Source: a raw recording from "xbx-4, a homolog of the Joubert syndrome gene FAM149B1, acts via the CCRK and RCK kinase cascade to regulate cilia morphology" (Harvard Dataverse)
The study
The authors study XBX-4, the worm homolog of the Joubert syndrome protein FAM149B1, in sensory cilia, in wild type and in mutants of dyf-18, which encodes the worm's CCRK kinase. The collection covers AWA, amphid and phasmid cilia, for kymographs and particle velocities. It includes recordings used for kymographs and others filed as not moving or discarded; which group this one belongs to is not stated.

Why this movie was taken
It is one of the dyf-18 mutant AWA recordings, to compare with wild type. It shows a live head at the cilia of the AWA olfactory neuron. Grey is XBX-4::GFP from a gpa-4-derived AWA promoter (promoter and tag order inferred from the file name); dendrites and autofluorescence may also appear. Single plane, one channel (488 nm), 245 frames 0.301 s apart, 0 to 73.4 s; 0.133 µm per pixel, field about 68 µm wide. No stimulus is recorded; age, immobilisation and orientation are unknown. Lightly smoothed, fixed contrast (gamma 0.6; bright spots may clip), no bleach correction. Probably motion-aligned, so shifting black edges and whole-image jumps or rotations may be artefacts.

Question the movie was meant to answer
Where is XBX-4::GFP in AWA cilia without normal DYF-18, and do any particles move along them, and if so how fast?

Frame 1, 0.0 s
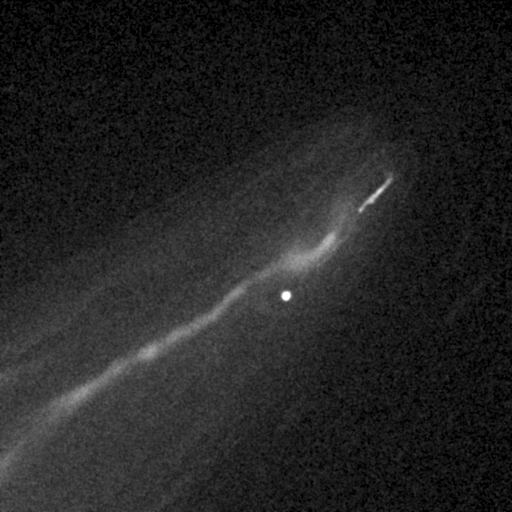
The AWA olfactory neuron sends a dendrite to the nose, where it ends in a cilium carrying receptors such as ODR-10, which detects diacetyl. In wild-type worms this cilium forms a branched tree of membrane, built and supplied by intraflagellar transport (IFT): kinesin-2 motors carry cargo outward and dynein returns it. DYF-18 (CCRK) acts with the kinase DYF-5 (MAK) to restrain this system. In other work, losing either kinase disturbed IFT and axonemal microtubules, making AWA cilia longer and less branched. The recording asks where XBX-4 resides without normal DYF-18, and whether it moves as IFT-like particles.

Here XBX-4::GFP fills the dendrite as a diffuse, uneven band and thickens near its anterior end, probably around the ciliary base, although no base marker confirms this. Beyond a dim interval, a thin, straight, unbranched line about 6 to 7 µm long points toward the nose tip. It may be the in-focus part of an AWA cilium, with the connecting stretch out of plane, but autofluorescent cuticle is not excluded. The brighter patches in the proximal dendrite may be local thickenings or protein accumulations. The compact, saturated spot beside the dendrite is unidentified. One frame cannot show whether any XBX-4 is moving.

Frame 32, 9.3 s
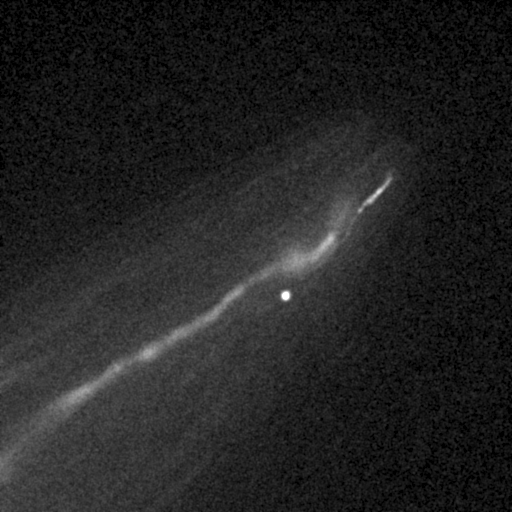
XBX-4 keeps the same broad distribution over these 9 s: it fills the dendrite, concentrates near the dendrite's anterior end, and marks the thin distal line. The patches in the proximal dendrite stay put, which fits local swellings or stable accumulations better than cargo in transit along the dendrite.

A faint thread, about 4 µm long, extends the distal line back toward the dendrite, so the line is part of a longer process rather than an isolated streak of cuticle. The thread does not meet the end of the thickened segment, however. It passes about 1 µm to one side and continues along its flank for roughly 3 µm. It may therefore be a branch that leaves farther back, near the ciliary base, or the cilium of another neuron, rather than the tip of this segment.

The distal line dims by about 10% while the thickened end and the dendrite brighten slightly, and the unattached spot dims with the line. XBX-4 passing from cilium to dendrite would not dim that spot, so slow focal drift is the likelier cause. Two brighter sites along the line, about 2 and 3.5 µm from its proximal end, stay in place, as bound protein or local thickenings would.

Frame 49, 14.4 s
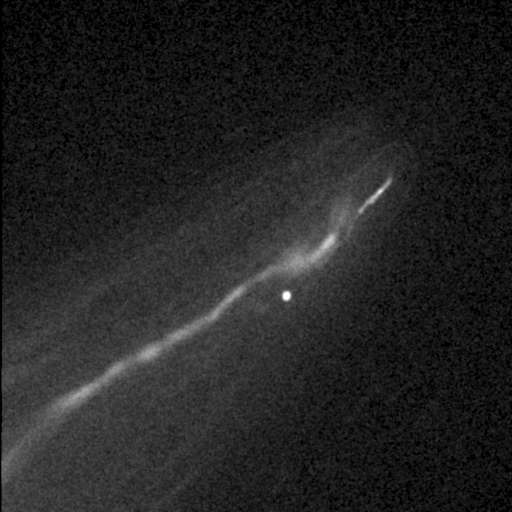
XBX-4 keeps nearly the same distribution over these 5 s. The thickened anterior end and the dendrite brighten by roughly 10% while the distal line loses about 5% and the unattached spot beside the dendrite dims too, so the optical plane is probably settling toward the dendrite rather than XBX-4 moving between pools. The proximal dendrite patches again stay in place, strengthening the case for swellings or stable accumulations.

The putative cilium remains a single line of about 6 µm, with no side branches in this plane and no growing accumulation at its tip. Its XBX-4 is uneven, but the brighter sites hold the positions they had at 9.3 s, so they are bound protein or thickenings rather than transport particles. The connecting thread keeps its brightness and still runs beside the thickened segment.

A steady distribution does not rule out transport: balanced outward and inward IFT would also leave the totals unchanged, and a diffuse or bound XBX-4 pool could hide small moving particles.

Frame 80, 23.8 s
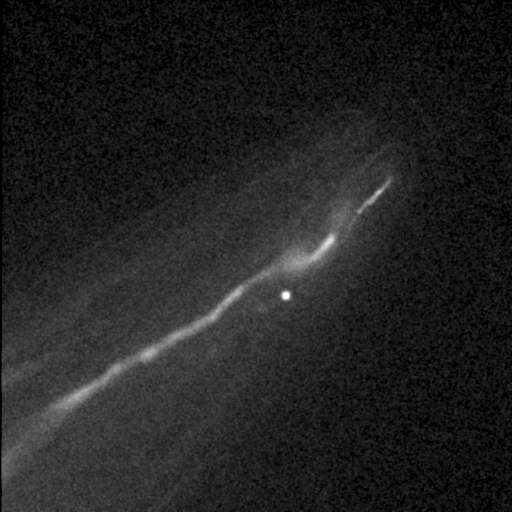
XBX-4 appears to shift from the putative cilium toward the dendrite over these 9 s, but slow focal drift is the better explanation. The distal line dims by about 16%, while the thickened anterior end and the whole dendrite brighten by nearly 20%. Export from the cilium would not brighten dendrite patches tens of micrometres away at the same pace, nor dim the unattached spot, which keeps fading with the line. Uniform bleaching cannot brighten the dendrite either. The connecting thread hardly changes, and no peak is seen travelling inward.

A diffuse band persists beside the thread and rises directly from the end of the thickened segment. It could be ciliary membrane leaving the focal plane, side branches, or part of a neighbouring process, so the single line cannot be taken as proof that this mutant cilium is unbranched. XBX-4 therefore still occupies the dendrite and probably a cilium without normal DYF-18, but how it gets there remains unresolved.

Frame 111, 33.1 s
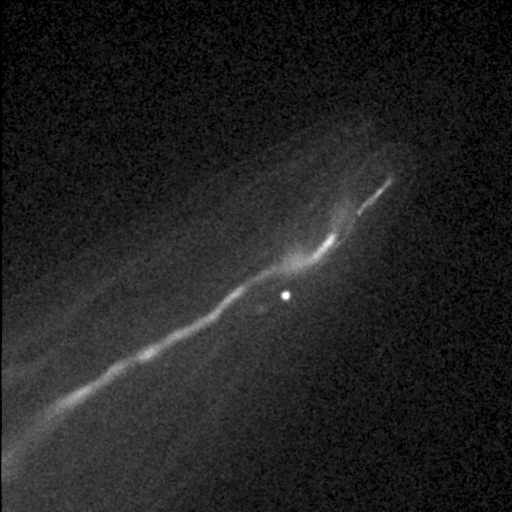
The XBX-4 pools stay in place for another 9 s, and the slow focal trend continues: the distal line loses about another 14%, while the thickened anterior end and dendrite gain slightly. The dendrite patches do not move, so there is no sign that the extra dendritic signal was carried there from the cilium.

The connecting thread keeps about the same brightness and course. It follows the flank of the thickened segment and stays clear of the diffuse band, which rises from the segment's end. The two are therefore separate processes or separate branches: the band continues the thickened segment, whereas the thread probably joins farther back or belongs to another cell.

Along the distal line, the brighter sites remain where they were, about 2 and 3.5 µm from its proximal end. The tip neither extends nor accumulates XBX-4. Nothing in this interval looks like a particle in transit, although faint IFT particles could be hidden in the steady pool.

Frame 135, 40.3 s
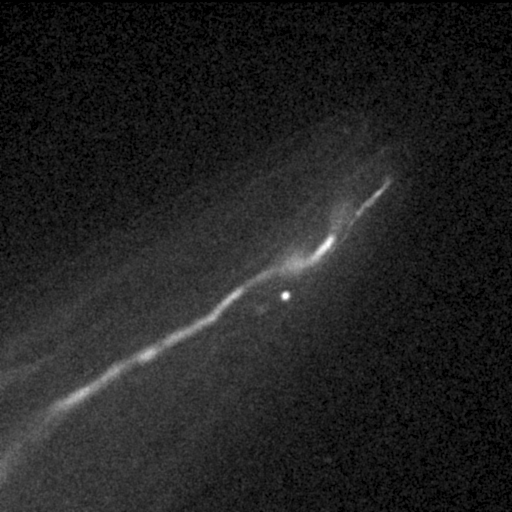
XBX-4 stays in the same pools for another 7 s, with no visible movement between them. The thickened anterior end gains about 20% and the dendrite about 10%, while the distal line no longer dims. Delivery from the cell body could raise the dendritic signal, but no front or particle advances along the dendrite, and the unattached spot keeps fading, so continuing focal drift remains more likely.

The clearest proximal dendrite patch has held its position along the process since the start. Cargo moving at even a tenth of a micrometre per second would have travelled about 4 µm in that time, so this patch is either a fixed swelling or anchored protein.

The distal line grades into the connecting thread, which still passes beside the thickened segment rather than entering its end. The diffuse band persists without resolving into branches. Along the distal line, XBX-4 is spread unevenly at fixed sites, with no build-up at the tip. This fits a mainly diffuse or bound pool, though faint, fast particles could go unnoticed.

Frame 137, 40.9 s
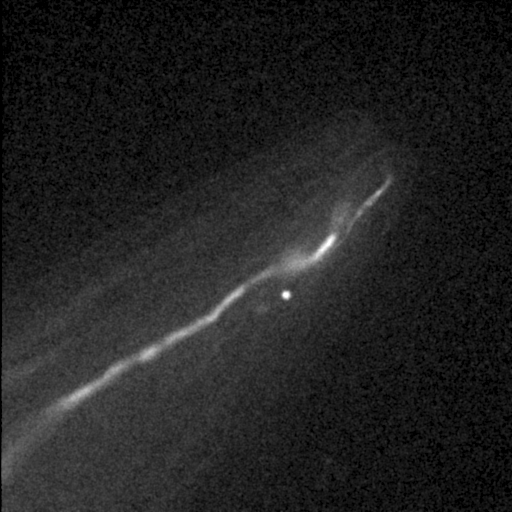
XBX-4 stays in the same dendritic and ciliary pools while the image of the head shifts slightly toward the nose. The dendrite, its brightest patch and the unattached spot all move by about 0.1 to 0.2 µm within 0.6 s. Because the spot has no connection to the neuron, this is tissue movement or motion alignment rather than kinesin-driven transport. The patches keep their spacing and brightness, again fitting fixed swellings or anchored protein. The point where the dendrite leaves the focal plane varies by several tenths of a micrometre from frame to frame, so its apparent shift here is no evidence of XBX-4 withdrawing.

The putative cilium keeps its length and the slight bend at its tip, without accumulating XBX-4 there.

At about 0.7 µm/s, typical of slower IFT, a particle would advance only about 0.4 µm here. No ciliary peak makes a clear shift beyond the tissue movement, but so short an interval cannot exclude transport.

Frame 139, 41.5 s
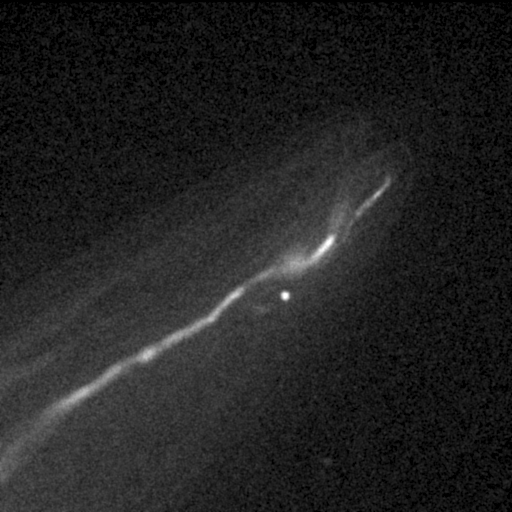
XBX-4 holds its distribution while the image of the head shifts back. The brightest dendrite patch, the nearby bend and the unattached spot all move rearward together by about 0.1 to 0.2 µm, reversing the previous step. Such a shared reversal is tissue displacement or motion alignment rather than dynein-driven transport, which would carry cargo along the dendrite independently of the spot. The patch looks slightly rounder, but a change this small and brief does not count as remodelling.

The connecting thread, the distal line and the bend at its tip are unchanged within frame-to-frame noise. A small peak stands out midway through the interval where thread and line meet. This site has been brighter than its surroundings since the start, so it is a fixed feature, such as a bend, thickening or bound XBX-4, rather than an IFT particle.

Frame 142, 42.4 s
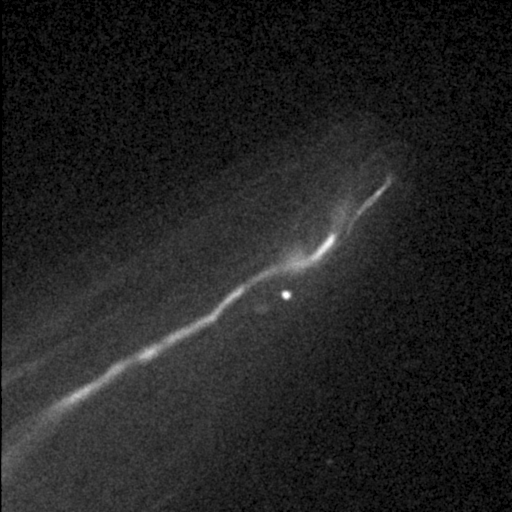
XBX-4 stays in the same pools, and its clearest concentrations along the presumed cilium are stationary over this 0.9 s. The small peak where the connecting thread meets the distal line stays within about 0.2 µm of the same place. At about 0.7 µm/s an IFT particle would have advanced roughly 0.6 µm, so the peak is a bend, local thickening or bound XBX-4. Fainter moving particles remain possible.

The connecting thread keeps its brightness, with no XBX-4 front advancing along it. The dendrite patch changes from round to elongated without travelling along the process. It, the dendrite around it and the unattached spot shift toward the nose together by about 0.1 to 0.2 µm, the third such shared step in 2 s. Slight head movement or image alignment fits this better than remodelling or transport.

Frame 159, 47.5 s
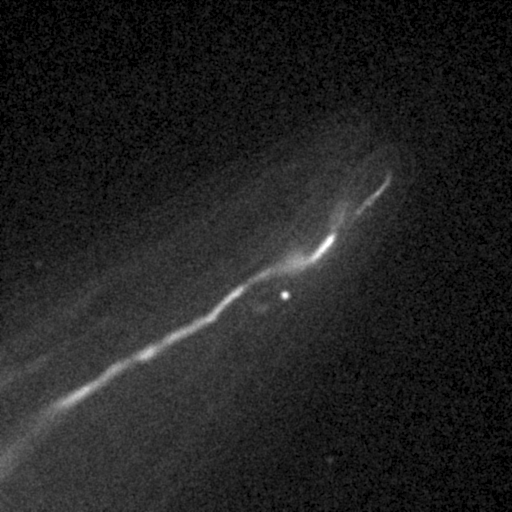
XBX-4 appears to leave the presumed cilium over these 5 s, but a focal change explains it better. The distal line loses about 10%, and the connecting thread loses about a third of its contrast, mostly after 46.5 s. Meanwhile the thickened dendrite end and the dendrite gain about 10%, and the unattached spot fades with the line, as a plane sinking toward the dendrite would produce. The proximal dendrite patch again holds its place, as anchored protein or a fixed swelling would.

The line looks thinner and beaded because its two fixed bright sites now stand out from a dimmer background. They remain about 2 and 3.5 µm from its proximal end, where they have been since the start, so they are bound protein or thickenings rather than particles in transit. The outermost tip keeps its slight bend without lengthening or accumulating XBX-4. The diffuse band is unchanged and still rises from the end of the thickened segment.

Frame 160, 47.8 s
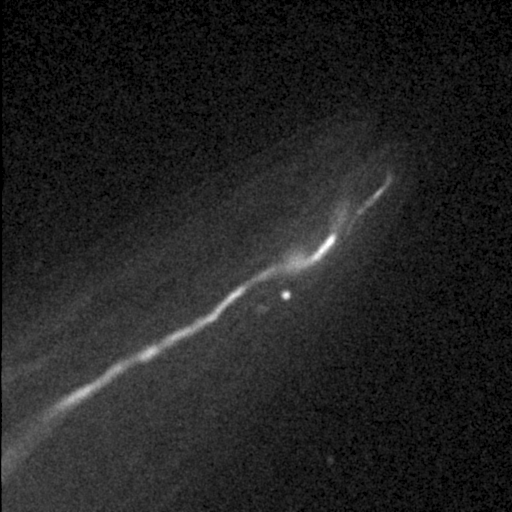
XBX-4 stays in the same pools over this single 0.3 s step, and the small changes fit a slight image shift better than transport. In the proximal dendrite, the brightest patch, its fainter neighbours and the bend ahead of them all move about 0.15 µm toward the nose while keeping their spacing, and the unattached spot moves about 0.1 µm with them. Motor-driven cargo would slide relative to the bend and would not carry the spot along, so this again points to fixed swellings or anchored protein.

In the putative cilium, the finest beading noted at 47.5 s has smoothed out, while the brighter site in its outer half remains. At about 0.7 µm/s an IFT particle would move only about 0.2 µm in this time and should still be recognisable nearby, so the fine beads were probably noise. Faint particles hidden in the diffuse pool remain possible. No XBX-4 enters along the thread, and the tip neither extends nor accumulates protein.

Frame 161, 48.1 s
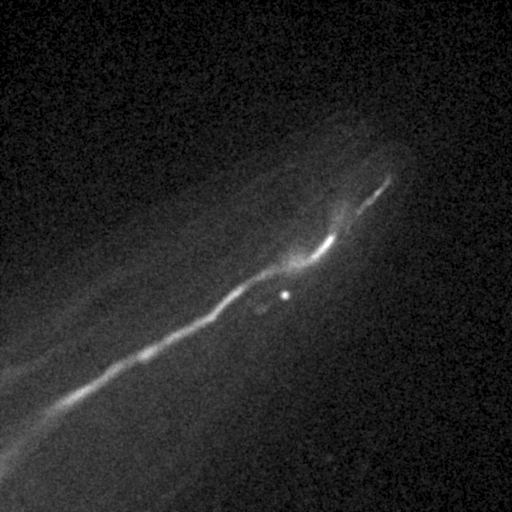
XBX-4 stays in the same pools over this 0.3 s step, and the image shifts back, reversing the movement noted at 47.8 s. The brightest dendrite patch, the bend ahead of it and the unattached spot all move rearward by roughly 0.1 to 0.2 µm. Such a quick, shared reversal points to tissue jitter or alignment rather than cargo switching between motors, and again fits anchored XBX-4 or fixed swellings. The patch looks slightly lopsided, a change too brief and small to count as remodelling.

The putative cilium looks beaded and slightly kinked again after being smoother one frame earlier. Its brighter site in the outer half is at the same place in both frames, whereas the finer beads have no partner nearby, although an IFT particle at about 0.7 µm/s would shift only about 0.2 µm. The first is therefore a fixed feature and the others are probably noise, though faint particles remain possible. The tip neither extends nor gains XBX-4.

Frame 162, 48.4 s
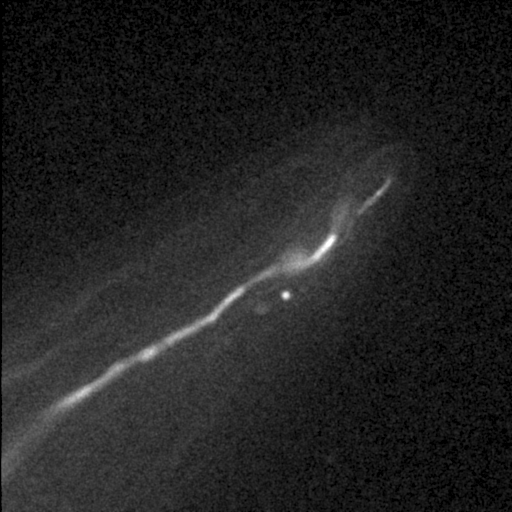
XBX-4 stays in the same pools over this 0.3 s step, and the image shifts toward the nose again by about 0.1 µm. The brightest dendrite patch, the dendrite around it and the unattached spot move together, so this is the shared jitter already seen at 47.8 and 48.1 s rather than cargo leaving the patch. The patch looks like a more even oval, a single-frame variation within a fixed swelling or anchored pool.

The diffuse band beside the thread keeps its width and brightness, so neither new membrane nor XBX-4 arrives there. The band rises from the end of the thickened segment, as a ciliary branch, expanded membrane or the main cilium leaving the focal plane would, but a process of the opposite AWA cannot be excluded.

The presumed cilium looks smoother again, with its brighter outer site and tip unchanged, as expected if the fine beading at 48.1 s was noise. No moving particle is identifiable.

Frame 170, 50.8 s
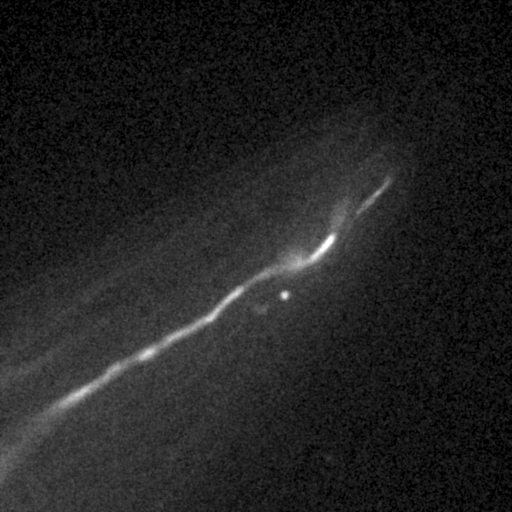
XBX-4 stays in the same pools over these 2.4 s, while the signal of the thickened end and the dendrite keeps rising by about 6%, in line with the slow focal drift. The diffuse band keeps its brightness, so nothing suggests membrane or XBX-4 entering or leaving it; whether it is a branch remains open.

In the dendrite, the brightest patch stays within about 0.1 µm of its place, whereas XBX-4 cargo moving at 0.7 µm/s would have travelled about 1.7 µm. The bend ahead of it lies about 0.2 µm farther rearward, and the unattached spot has shifted by about 0.1 µm in the same direction. This is therefore movement of the whole image rather than flexing of the dendrite.

The presumed cilium keeps its length and its tip position, with no XBX-4 build-up. No peak travels along it, which fits a mostly diffuse or bound pool without excluding faint particles.

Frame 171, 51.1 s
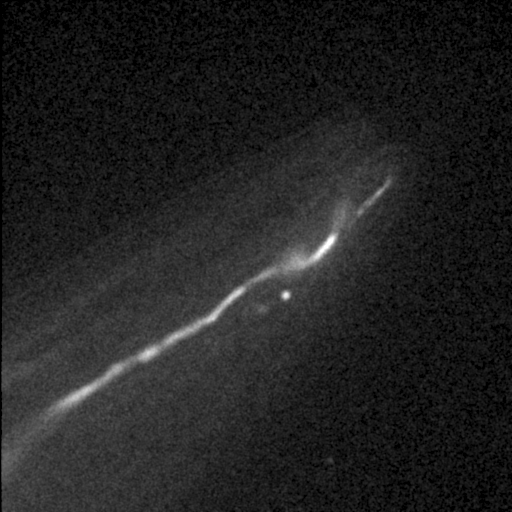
XBX-4 stays in the same pools over this 0.3 s step, and the image of the head shifts slightly again. The brightest dendrite patch, the bend ahead of it, the thickened anterior end and the presumed cilium all move roughly 0.1 to 0.2 µm toward the nose. The unattached spot shifts with them, so this is whole-tissue movement or motion alignment rather than kinesin-driven transport. It undoes the small rearward displacement present at 50.8 s.

The brightest patch looks softer, but its signal is unchanged within noise, so XBX-4 is not spreading out of it.

The presumed cilium keeps its length, with no tip build-up and no distinct particle to follow. The adjacent diffuse band is unchanged and still does not resolve into a branch.

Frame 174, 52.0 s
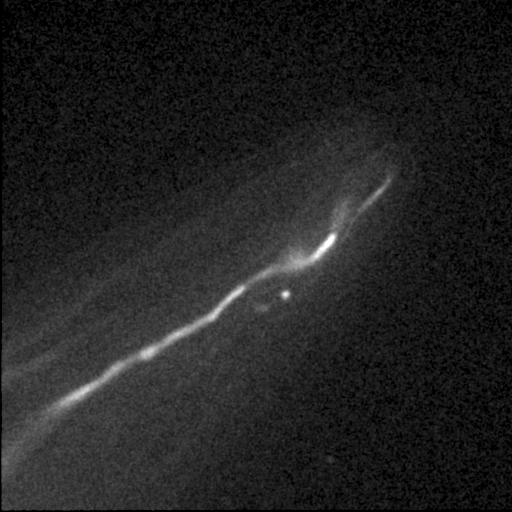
XBX-4 stays in the same pools over this 0.9 s. The thread that extends the distal line rearward is slightly easier to trace than a second earlier, though still dimmer than before 47 s. It runs smoothly into the line but passes beside the thickened segment, so its return does not show that the two are one process. No XBX-4 front advances along it, so a small focal change probably explains it. The line keeps the slight bend at its tip and its length, as a stable cilium would.

Faint beading midway through the interval smooths out without a peak that travels. The brightest dendrite patch stays within 0.1 µm, whereas cargo at 0.7 µm/s would have moved about 0.6 µm, again fitting anchored protein or a fixed swelling.

A faint strand roughly parallel to the proximal dendrite could be the opposite AWA's dendrite or autofluorescent tissue, so neither the diffuse band nor the thread can yet be assigned to this neuron with confidence.

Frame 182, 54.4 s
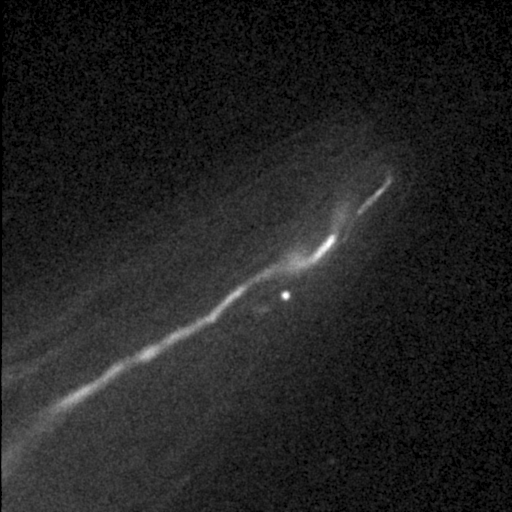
XBX-4 signal rises to its peak in the dendrite and then begins to fall abruptly at the end of these 2.4 s. Until about 53.9 s the thickened anterior end and dendrite are at their brightest so far, with the distal line, thread and unattached spot at their dimmest. In the last 0.6 s the dendrite loses about 20% and the thickened end about 13%, while the distal line gains about 20% and the spot nearly doubles in signal. The spot is not part of the neuron, and the dendrite dims along its whole length at once, so this is a sudden focal change rather than XBX-4 moving into the cilium.

The brightest patch does not travel, whereas cargo at 0.7 µm/s would have covered about 1.7 µm, so anchored protein or a fixed swelling remains the better reading. No XBX-4 peak crosses between thread and line in either direction. The line keeps its length and tip, without terminal build-up, though faint moving particles cannot be excluded. The adjacent diffuse band is unresolved.

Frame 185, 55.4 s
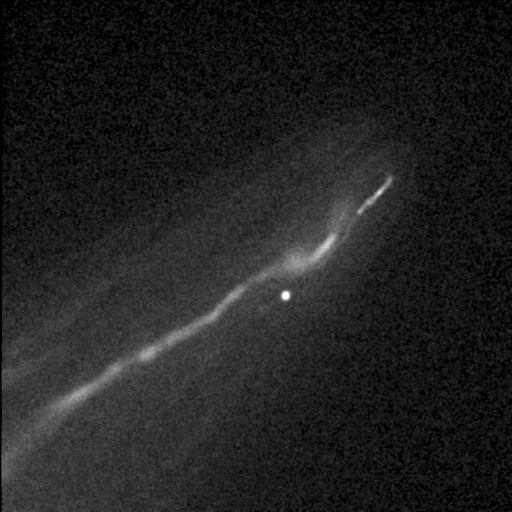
XBX-4 seems to move from the dendrite into the presumed cilium over this second, but the abrupt focal change that began at about 54.2 s explains it. The distal line brightens by about 45% while the thickened end loses about a third and the whole dendrite about a quarter, most of it in the last 0.3 s. Protein would need far longer to redistribute over tens of micrometres of dendrite, and the unattached spot brightens together with the line. The thread beside the thickened segment also regains its contrast, with no front advancing along it. The neuron now looks much as it did in the first 10 to 20 s, so the slow dimming of the line up to 54 s was largely focal drift rather than bleaching or export.

The sharper line shows its uneven XBX-4 again. The bright sites at its proximal end and about 3.5 µm farther out are at the positions they have held since the start, so they are bound protein or thickenings rather than IFT particles. The tip remains fixed, with no build-up.

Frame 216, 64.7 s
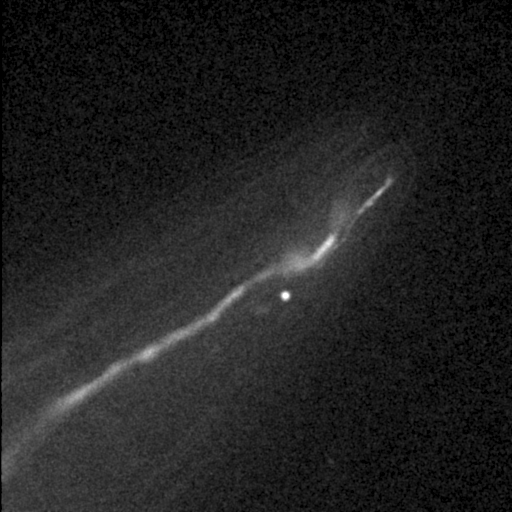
XBX-4 stays in its pools over these 9 s, and the slow focal trend seen before 54 s resumes. After the line peaks at about 56 s, it loses roughly a quarter of its signal, while the thickened dendrite end regains about 20% and the dendrite about 15%; none has returned to its level just before the jump. Read alone, this would suggest XBX-4 returning to the base, but no peak travels inward, and the unattached spot fades again with the line.

The small peak at the line's proximal end and the brighter one about 3.5 µm farther out become less conspicuous as the line dims, but both stay where they were. Fixed thickenings or bound XBX-4 therefore fit better than particles arriving and leaving.

The brightest dendrite patch holds its place, whereas cargo at 0.7 µm/s would have moved over 6 µm. The ciliary tip neither extends nor clearly accumulates XBX-4; faint, fast particles remain possible.

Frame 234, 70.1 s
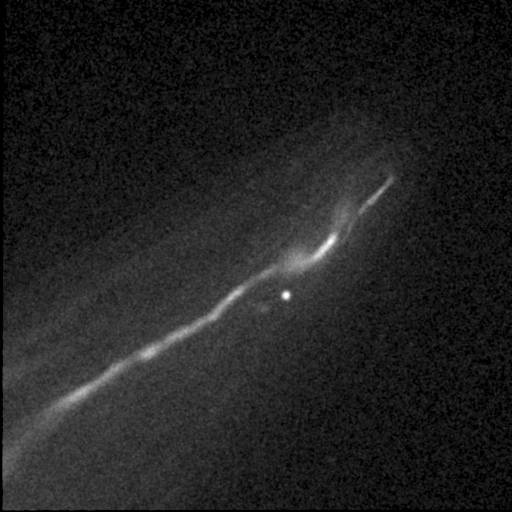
XBX-4 stays in the same pools over these 5 s, with no visible net transfer from the thickened dendrite end into the presumed cilium. The slow trend continues: the distal line and the unattached spot dim by a further step while the thickened end and dendrite gain about 12%, as continuing focal drift would produce.

The thread keeps its brightness and again follows the flank of the thickened segment rather than continuing from its tip. A branch leaving near the ciliary base, or a neighbouring process passing close by, fits this course better than a direct extension of the segment. The diffuse band, in contrast, does rise from the segment's end.

The small peak at the distal line's proximal end stays within about 0.3 µm over the last 2.7 s, when an IFT particle at 0.7 µm/s would cover nearly 2 µm. It has stood at this site since the start, so it is a bend, thickening or bound XBX-4. The dendrite patch also holds its place, and the tip neither extends nor accumulates protein. Faint, fast particles remain possible.

